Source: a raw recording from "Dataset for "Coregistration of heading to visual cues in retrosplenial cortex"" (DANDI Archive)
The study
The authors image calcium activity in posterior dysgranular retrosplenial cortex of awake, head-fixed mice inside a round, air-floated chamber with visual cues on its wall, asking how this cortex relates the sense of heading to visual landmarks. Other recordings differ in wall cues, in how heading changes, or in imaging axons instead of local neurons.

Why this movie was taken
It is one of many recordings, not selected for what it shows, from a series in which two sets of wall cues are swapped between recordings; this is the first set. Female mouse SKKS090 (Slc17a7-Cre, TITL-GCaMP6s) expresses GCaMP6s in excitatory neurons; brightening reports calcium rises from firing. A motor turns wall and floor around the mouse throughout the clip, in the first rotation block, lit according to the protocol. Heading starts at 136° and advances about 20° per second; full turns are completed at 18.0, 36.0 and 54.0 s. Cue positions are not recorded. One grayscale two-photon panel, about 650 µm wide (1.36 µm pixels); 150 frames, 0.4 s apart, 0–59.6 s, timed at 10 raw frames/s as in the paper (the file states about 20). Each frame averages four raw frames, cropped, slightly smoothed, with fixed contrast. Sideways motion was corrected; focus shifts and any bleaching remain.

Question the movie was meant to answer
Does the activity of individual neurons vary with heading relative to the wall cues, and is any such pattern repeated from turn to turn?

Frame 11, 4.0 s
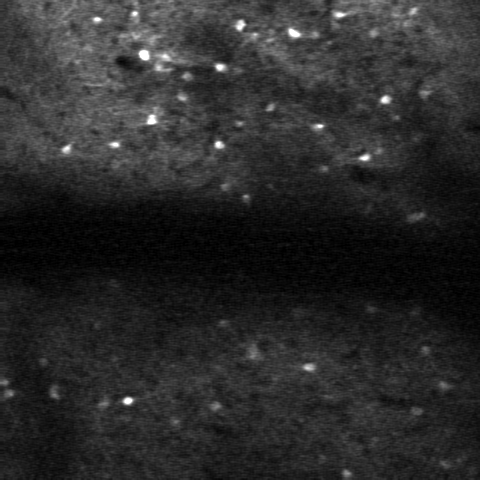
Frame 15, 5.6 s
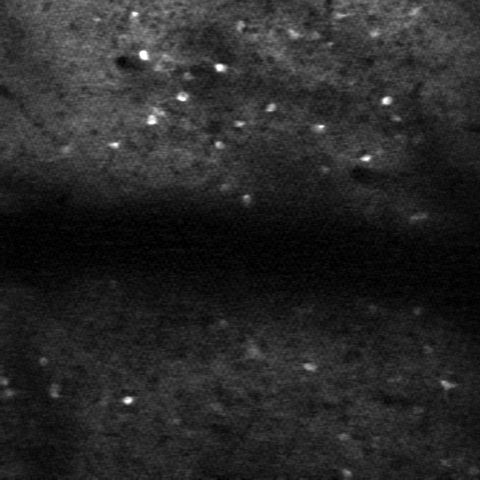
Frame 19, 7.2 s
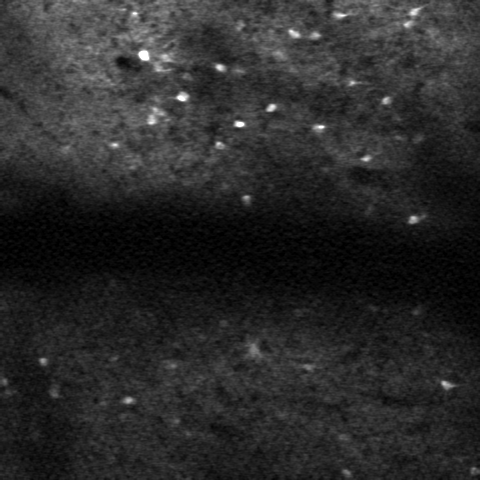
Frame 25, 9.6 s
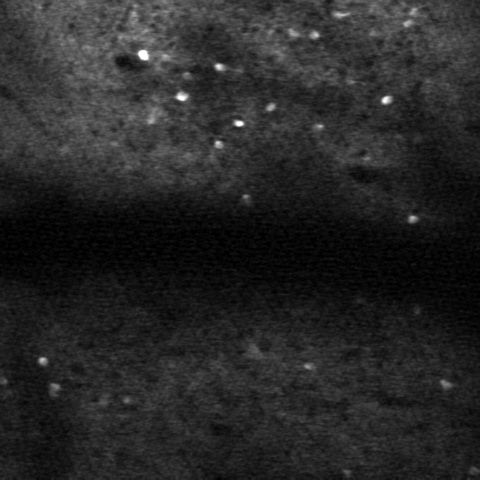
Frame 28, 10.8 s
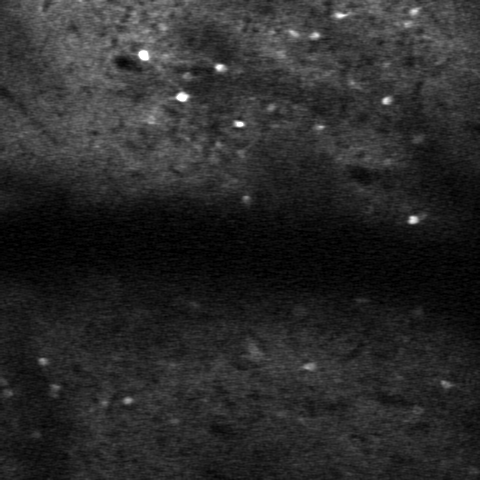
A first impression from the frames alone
One neuron brightens about twice per turn, at roughly opposite headings. Seen: this soma is bright at 4.0 s (216°), weak but present at 12.8-14.8 s (32-72°), clear at 22.8 s (232°), bright at 30.4 s (24°), clear at 40.8-42.4 s (232-264°), and very bright at 50.8-52.0 s (72-96°). In sampled frames it is near background at 9.6-11.6, 18.4-20.8, 28.8, 34.0-35.6, 45.6-47.6 and 54.4-56.0 s. The earlier notes discuss a repeat only in the phase after 0°; the opposite phase also seems to recur. Established: two-lobed, landmark-dominated directional firing has been described in dysgranular retrosplenial cortex of rats in two-fold symmetric surroundings. Inference: this cell may respond to two similar-looking views about half a turn apart. Against this: the amplitudes differ greatly, the second lobe wanders from 24° to about 96°, the cell is also visible at 0.0 and 37.2 s (136-160°), it is only faint at 57.6 s, and some peaks lie near depth excursions or lattice frames.

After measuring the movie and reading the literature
Cell's rough twice-per-turn flashes overlap whole-field brightening
One mouse brain cell tends to light up about twice per turn of its surroundings, but 6 of its 10 flashes in this minute came as the whole imaged field briefly brightened, so the movie does not show that the cell recognises two similar-looking views.

What decides the cause could not be tested: no behaviour, cue images, dark turns or later turns are available. What follows concerns one cell of 160 in one minute.

A motor turned a patterned chamber around a head-fixed mouse every 18 s. The first reader saw one small retrosplenial neuron brighten about twice per turn and suggested that it responds to two similar views.

The flashes are seen and calcium-like: an isolated soma, sideways motion of at most 0.6 px, several-fold rises, decay over seconds. Lobe onsets at 8, 10 and 26° alternate with 208, 201 and 204°. The cell has the strongest twice-per-turn component of 160 (0.27) and almost no once-per-turn component, also without lattice frames or the early focus excursion. But the lobe due at 57 s is almost absent, extra rises occur near 67, 139 and 167°, and the strongest of 160 matched noise traces would do as well 27% of the time. Clean synthetic two-lobed cells score 0.67. "Twice per turn" is therefore a tendency, and a 3.3-turn excerpt could produce it by chance.

The field as a whole also pulses. In six pulses examined, neuropil brightened by a median 5-9% in 162-168 of 169 blocks, several near 15-26° and 200°. The field mean has a half-turn component (p about 0.0005), absent in four of four other testable movies. The target follows the field at zero lag (r=0.49, third of 160), beyond half-turn timing and the structure index (partial r=0.39, none of 140 shifts as high), and with distant neuropil (r=0.45). Removing field terms cuts its half-turn activity from 0.165 to 0.093; removing the structure index alone cuts it to 0.075, so focus is not fully cleared.

Against this reading: only 6 of 10 target events coincide with a pulse, which random shifts match 7% of the time, and 11 of 17 pulses have no event within 0.4 s. Removing the field mean from the raw trace does not weaken its rhythm. The pulses could be arousal, movement, shared visual drive or laser power. Laser power could not make the cell's own rises, and the link survives correction for it.

The two-similar-views reading is not supported: remapping walls had four different quadrants, and the population shows no 180° similarity. Two-lobed retrosplenial cells are already reported by the source paper with symmetric cues and in rats in symmetric enclosures; locomotion-modulated ones are known too. I score it low.

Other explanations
1. Chance rhythm alone, from 160 cells (about 25%). For: familywise P=0.27, segment-shuffle p=0.12, 3.3 turns. Against: onsets at 8/10/26° and 201-208° are regular; the coupling to the field exceeds all shifts.
2. Two-lobed landmark or visual response, perhaps shared with the neuropil (about 15%). For: lobes near half a turn apart. Against: the Methods describe four quadrants, each with a different stimulus; no 180° peak in the population vector; event at 75°; missing lobe at 57 s.
3. Focus movement (about 10% as main cause). For: trace r=-0.47 with the structure index, whose h2 is 0.19-0.20; removing this index reduces activity h2 more than removing the field mean (0.075 against 0.093). Against: many index dips are lattice interference; rises at 30.0 and 48.4 s have little dip; multi-second decays; the rhythm survives excluding the 3-7 s excursion.
4. Laser power or detector gain could make the field pulses, since they are multiplicative and almost uniform. It cannot make the cell's several-fold rises, and the link survives dividing by the field mean (r=0.45, 0 of 134 shifts).
5. Seam, motor or floor cue twice per turn exciting the mouse: a possible trigger for the best explanation. The other four movies lack the rhythm; not separable.

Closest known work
Nearest: PMC10082791 (source, opened, passages): same area, indicator and method; bimodal cells with symmetric A-B-A-B cues. Left over here: one weak, confounded candidate under four different quadrants, which is not established as new.
PMC9761682 (opened, abstract and passages): rat RSC tuning mirrors environment symmetry; freely moving; multidirectionality not reported in naive rats in single compartments.
PMC6055052 (opened, passages): model summarising Jacob et al. 2017 bidirectional cells in a two-compartment space; unequal lobes resemble this, geometry differs.
PMC6124005 (opened, passages): RSC head-direction cells with two opposing landmarks and a bipolarity test; freely moving rats.
PMC7438634 (opened, abstract and passages): locomotion modulation of single neurons is more pronounced in RSC than V1; running was measured there, not here.
PMC10238096 (search abstract only): behavioural-state signal shared across dorsal cortex in neuromodulatory axons; plausibility only.

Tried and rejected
Additive light leak: rejected for five of six pulses tested (intercept near zero against local brightness); the 3.2 s pulse was uninformative.
Lattice interference as the source: rejected, trace h2 stays rank 1 without those frames.
Sideways motion: at most 0.6 px.
Population-wide two-fold map: no 180° peak.
Neuropil spill: annulus subtracted, and distant lower-field neuropil gives the same link.
My first marker was about 33 px off and was corrected after; one script stopped with an error and was rerun.
Power: the AR(1) familywise test is conservative; no cell passes for harmonic 1 either, in any of five movies. Synthetic two-lobed cells would pass. Ideal dark, swapped-cue and behaviour tests could not be run.
Data handling: averaging four raw frames, 0.7 px smoothing and fixed contrast cannot make multi-second rises in one soma. Averaging may leave the lattice beat, and the one-minute excerpt of 3.3 turns could by itself make an irregular cell look rhythmic. The 0.4 s frames limit onset timing to about 8°.

